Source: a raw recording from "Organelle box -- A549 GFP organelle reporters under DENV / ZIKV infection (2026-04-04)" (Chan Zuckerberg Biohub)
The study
Live human lung adenocarcinoma cells (A549), each well carrying one GFP-tagged organelle marker, were imaged in 3D on a spinning-disk confocal every 6 h under three conditions: uninfected, Dengue virus and Zika virus. The collection allows organelles to be compared across these conditions. For this marker there is one well per condition; fields of one well may overlap and are not independent replicates.

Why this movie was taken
It is one of 8 fields of the Zika well (A3), not chosen for what it shows. Left panel: GFP-tagged LAMP1, a lysosome marker, as a maximum projection that may not span the cells' whole depth; gamma 0.7, contrast fixed across movies, brightest parts can saturate. Right panel: label-free phase of the same field, one plane. No channel reports which cells are infected. Five frames, at 0, 6, 12, 18 and 24 h after the first; filming began a few hours after virus was added (exact delay and dose not given). Scale 0.352 µm per pixel. Cells can move, divide or detach unseen between frames. Bleaching, drift and focus are not corrected.

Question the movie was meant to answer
Do the amount, brightness or distribution of LAMP1 signal, or the cells' shape and number, change over 24 h in the Zika-virus well, and does any change differ from the uninfected and Dengue wells?

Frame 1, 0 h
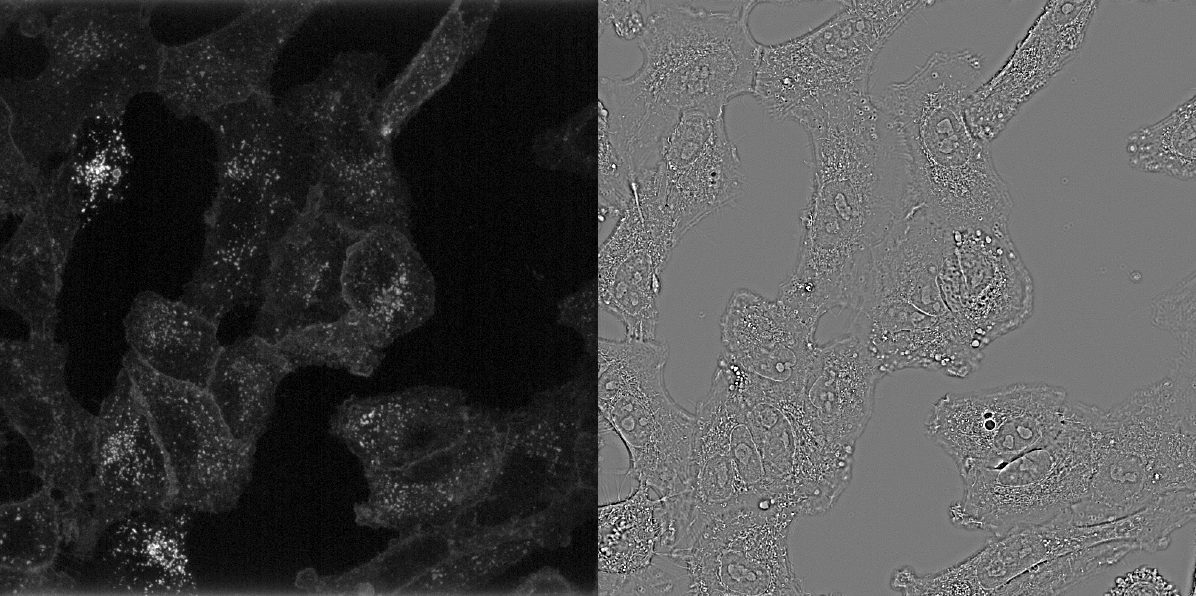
These A549 lung epithelial cells carry GFP on LAMP1, a heavily glycosylated protein of late endosome and lysosome membranes. Newly made LAMP1 leaves the Golgi for lysosomes either directly or through the plasma membrane and endocytosis, while motors on microtubules set whether lysosomes cluster by the nucleus or spread outward. From other work, Zika virus enters by endocytosis, fuses in acidified endosomes and replicates on remodelled ER, so infection could alter lysosome number, position or turnover. Nothing here identifies infected cells, and filming began hours after virus addition, so this is not a pre-infection baseline.

At this point the culture looks largely healthy: most cells are flat and attached, with clear nuclei and nucleoli, in a sheet with open gaps. Their lysosomes are separate puncta, scattered or loosely gathered beside nuclei. A fainter LAMP1 signal outlines cell edges and contacts, consistent with a surface pool, though overlapping membranes add up in projection. Two cells hold much brighter, denser puncta with little surface haze, perhaps because they express or sort the reporter differently; infection cannot be inferred. One cell in the central cluster has round vesicles or blebs along its margin, possibly early stress.

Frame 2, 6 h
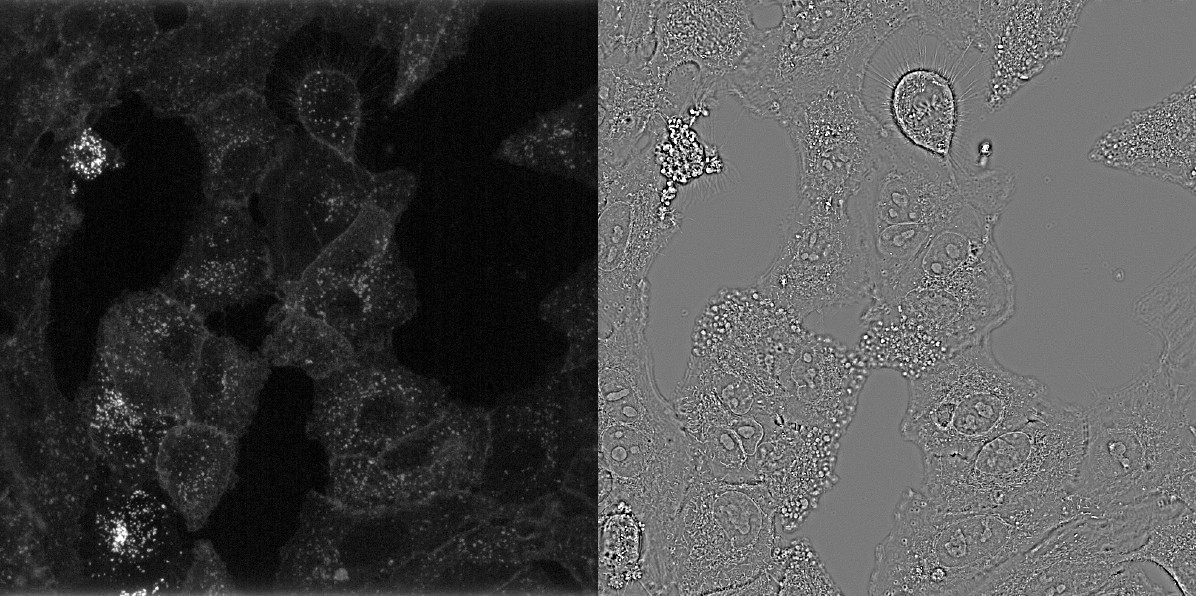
Division and death now occur side by side in a sheet that mostly stays spread. The LAMP1-bright cell by the left gap, flat at 0 h, has apparently collapsed into a blebbed cluster, its lysosomes packed into a small clump; this looks like apoptosis. A thick, granular cell at the lower left edge has also rounded and blebs around its rim, without such bright LAMP1, and is probably dying too. Near the top, another cell has retracted to a teardrop about 23 by 30 µm, ringed by retraction fibres that mark its former footprint. It has lost its clear nucleus and nucleoli, and short rod-like bodies lie at its centre, so it is most likely in mitosis, with separate lysosomes scattered around the chromosomes.

Around the central gaps, several attached cells now carry crowds of round vesicles or blebs, as one cell did earlier. Their LAMP1 remains small puncta plus surface haze without matching large rings, arguing against swollen lysosomes. Surface blebs or ER-derived vacuoles are possible. Zika-infected neural progenitors do form many cytoplasmic vacuoles (PMC7697661), but uninfected A549 cells in this dataset show similar crowded edges at this time, so the vesicles are no sign of infection. Elsewhere, cells have shifted and spread, and the LAMP1 haze and number of puncta in typical cells are almost unchanged.

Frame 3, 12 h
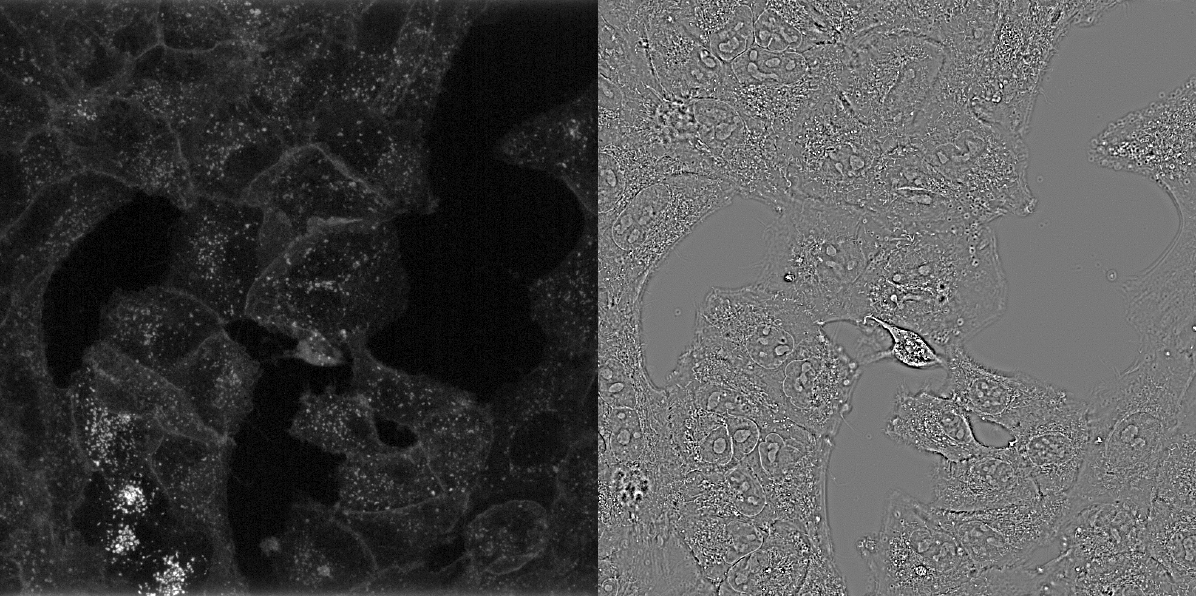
The sheet is closing its gaps, and most of the edge vesiculation seen at 6 h was reversible. Cells at the top have spread into a continuous layer, with surface LAMP1 marking their contacts. The vesicle-crowded cells around the central gaps are mostly smooth again, which favours transient surface blebbing over progressive virus-induced ER vacuolation.

The LAMP1-bright cells at lower left have become more numerous. The single dense cluster fully in view at 6 h is replaced by two, each beside its own nucleus in adjoining flat cells, while a third cluster, cut by the field edge before, has come further into view. The pair probably are daughters that each inherited part of the bright lysosome pool. The retracted mitotic cell near the top has given way to flat cells, which fits completed division, although neither division was caught.

The collapsed LAMP1-bright cell has disappeared. Dark granules with a few bright LAMP1 puncta sit in the sheet near its former site, and a second group of granules lies near that of the blebbing cell at the left edge, so neighbours may be taking up both remains. At the central gap, one cell, perhaps one of those vesiculated earlier, is now a small spindle. Its stronger LAMP1 haze probably reflects membrane stacked in a thicker body.

Elsewhere lysosomes remain small scattered or juxtanuclear puncta, with no consistent shift in position.

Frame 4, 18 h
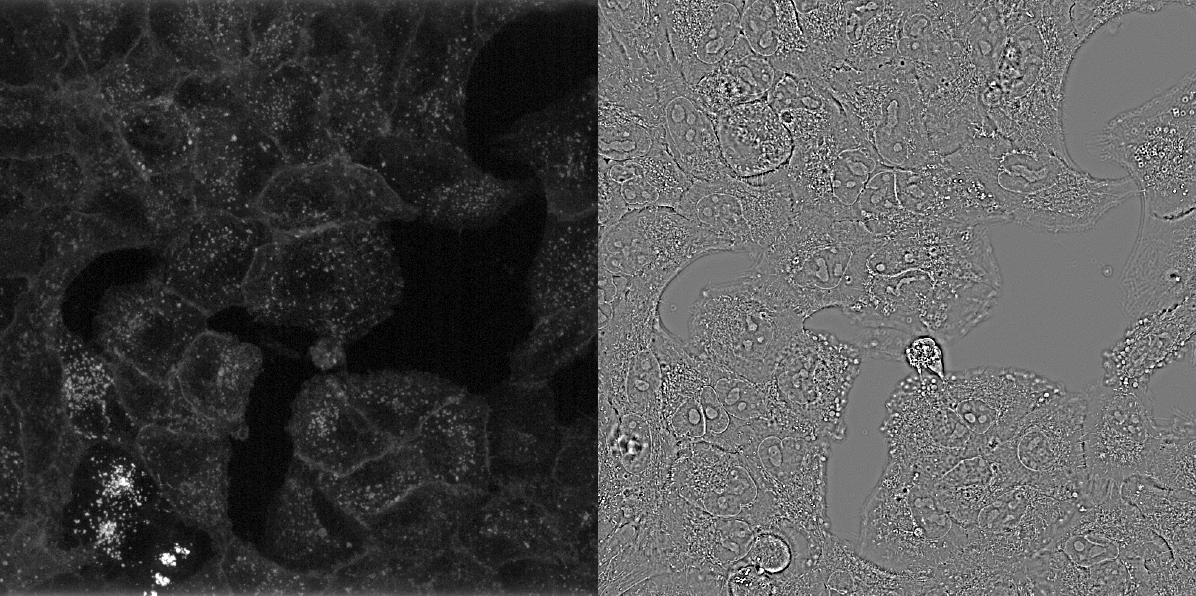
The sheet keeps closing its gaps and dividing, while blebbing returns at its free edges. An upper cell has reached across the large right-hand gap to the opposite cells, and the lower cluster has spread and tightened. Yet the cells bordering the central gap again carry many round vesicles or blebs, so this edge behaviour comes and goes. At the left cell's margin, one protrusion has a faint LAMP1 outline, which fits a surface bleb, although most vesicles show no clear outline.

At the lower edge, the third LAMP1-bright cell has most likely reached late mitosis. Two smooth round bodies sit pressed together on a broad flat footprint, and each holds its own saturated LAMP1 clumps, as expected if the lysosomes gathered into both future daughters before the cells respread. The neighbouring bright clusters remain dispersed. In the upper left, another cell about 26 µm across has rounded up, with fibres along one edge and clumped material in place of a nucleus; its LAMP1 puncta lie around a clear centre, so it is probably in early mitosis.

The small spindle cell has rounded into a compact granular ball about 13 µm across, about half the width of that mitotic cell and without a partner, so it is probably dying. Lysosomes elsewhere show no clear shared shift in position.

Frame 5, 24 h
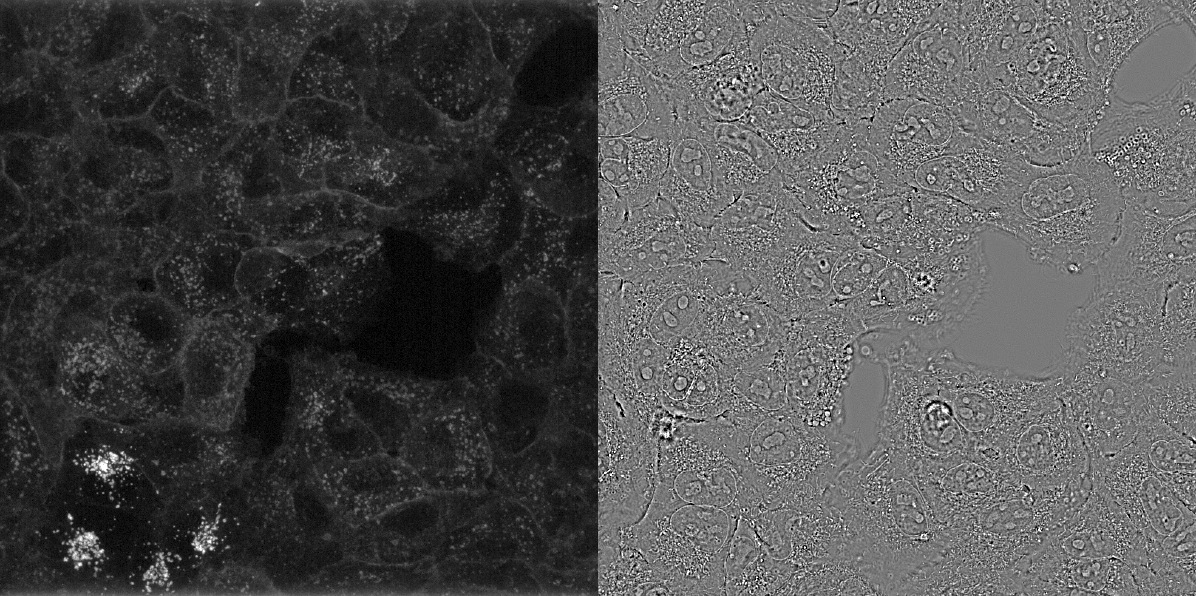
The sheet is nearly closed: cells cover about 94% of the field, the left gap is filled, cells have joined across the upper right, and thin lamellae narrow the rest. Division has contributed strongly, since roughly 50 nuclei are now visible against about 26 at 0 h, though some cells may have moved in. Blebbing has eased along much of the central gap, but the left cell's margin and an upper-right cell remain vesicle-rich.

The two round bodies at the lower edge have given way to flat cells with two dispersed, punctate LAMP1 clusters, as expected if the daughters respread after mitosis and their packed lysosomes moved outward again. With the pair already present, four LAMP1-bright cells now lie together, each with its own nucleus.

The granular ball has left its site. A dark-rimmed body within the lower cluster, beside a nucleus, could be an engulfed corpse, but its origin is uncertain. Dark granules persist in the left sheet.

In typical cells lysosomes remain small, scattered or juxtanuclear. Their strongest puncta have become rarer since 0 h, by about a third per unit area, while the diffuse haze is slightly higher. Uninfected and Dengue fields show a similar fall in strong puncta as they fill in, so crowding, bleaching or focus are likelier causes than Zika.

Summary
LAMP1-GFP travels from the Golgi to lysosomes, partly through the plasma membrane (PMC13193097), so it labels lysosomes as puncta and cell borders as a fainter haze. Motors on microtubules set whether lysosomes gather by the nucleus or spread out. At 0 h these A549 cells formed an attached sheet with wide gaps. By 6 h one LAMP1-bright cell had collapsed into a blebbed cluster, apparently apoptotic, a second blebbing cell had rounded at the left edge, a teardrop cell had most likely entered mitosis, and cells at the central gaps were crowded with vesicles or blebs. By 12 h most had smoothed, a LAMP1-bright cell had probably divided, and one cell had shrunk to a spindle. At 18 h vesicles had returned at free edges, a second LAMP1-bright cell was most likely finishing mitosis with its lysosomes clumped in two round bodies, another cell had rounded in the upper left, and the spindle had become a granular ball, gone from its site by 24 h. By 24 h cells covered about 94% of the field, up from 68%, so growth and spreading outweighed loss.

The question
Cell cover and number rise (visible nuclei from roughly 26 to 50, counted by eye), and total LAMP1 signal rises with them. Typical cells keep small scattered or juxtanuclear puncta, judged by eye. Between 0 and 24 h their strongest puncta become about a third rarer per unit area and the haze slightly higher. Compared with two uninfected fields, two Dengue fields and a second Zika field, this is not distinctive: strong puncta fell by about 35 to 60% in the uninfected fields, 50 to 55% in the Dengue fields and 45% in the other Zika field, and cover rose to about 98% in all five. The Zika fields kept more strong puncta than the others at 24 h, but were already at the high end at 0 h, so a well difference explains this as well as infection does. Vesicle-crowded edges and mitotic retraction also occur in uninfected cells. No Zika-specific change is therefore shown. With one well per condition, no infection label and bleaching uncorrected, a modest, late or infected-cell-only effect could be missed.

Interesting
1. Very bright clusters at the lower left, with little surface haze around them, go from one full cluster plus one cut by the field edge at 6 h to three at 12 h and four at 24 h. This is probably a dividing lineage inheriting a distinct reporter level or sorting state. The increase is clear, the lineage moderately so, because cells could enter from outside the field. Similar bright cells occur in an uninfected field, so infection is not needed. Track with frames every few minutes, and compare surface with total LAMP1.

2. Vesicles recur at the central gap, and an upper-right cell stays vesicle-rich at 18 and 24 h without clear LAMP1 rings. Edge blebbing and ER vacuolation may be separate processes. The recurrence is fairly clear; the identity is not. Image membrane and ER markers, then stain for Zika antigen, alongside the uninfected cells, which also show crowded edges.

3. Dark granules near the sites of both cells lost after 6 h, present at 12 to 24 h, and a dark-rimmed body in the lower cluster at 24 h could be corpses taken up by neighbours. Airway epithelial cells can ingest apoptotic cells (PMC7448217). Confidence is moderate for the granules, because they appear where dying cells had been, and low for the body. Test with pH-sensitive corpse labelling and 3D imaging of LAMP1 recruitment.

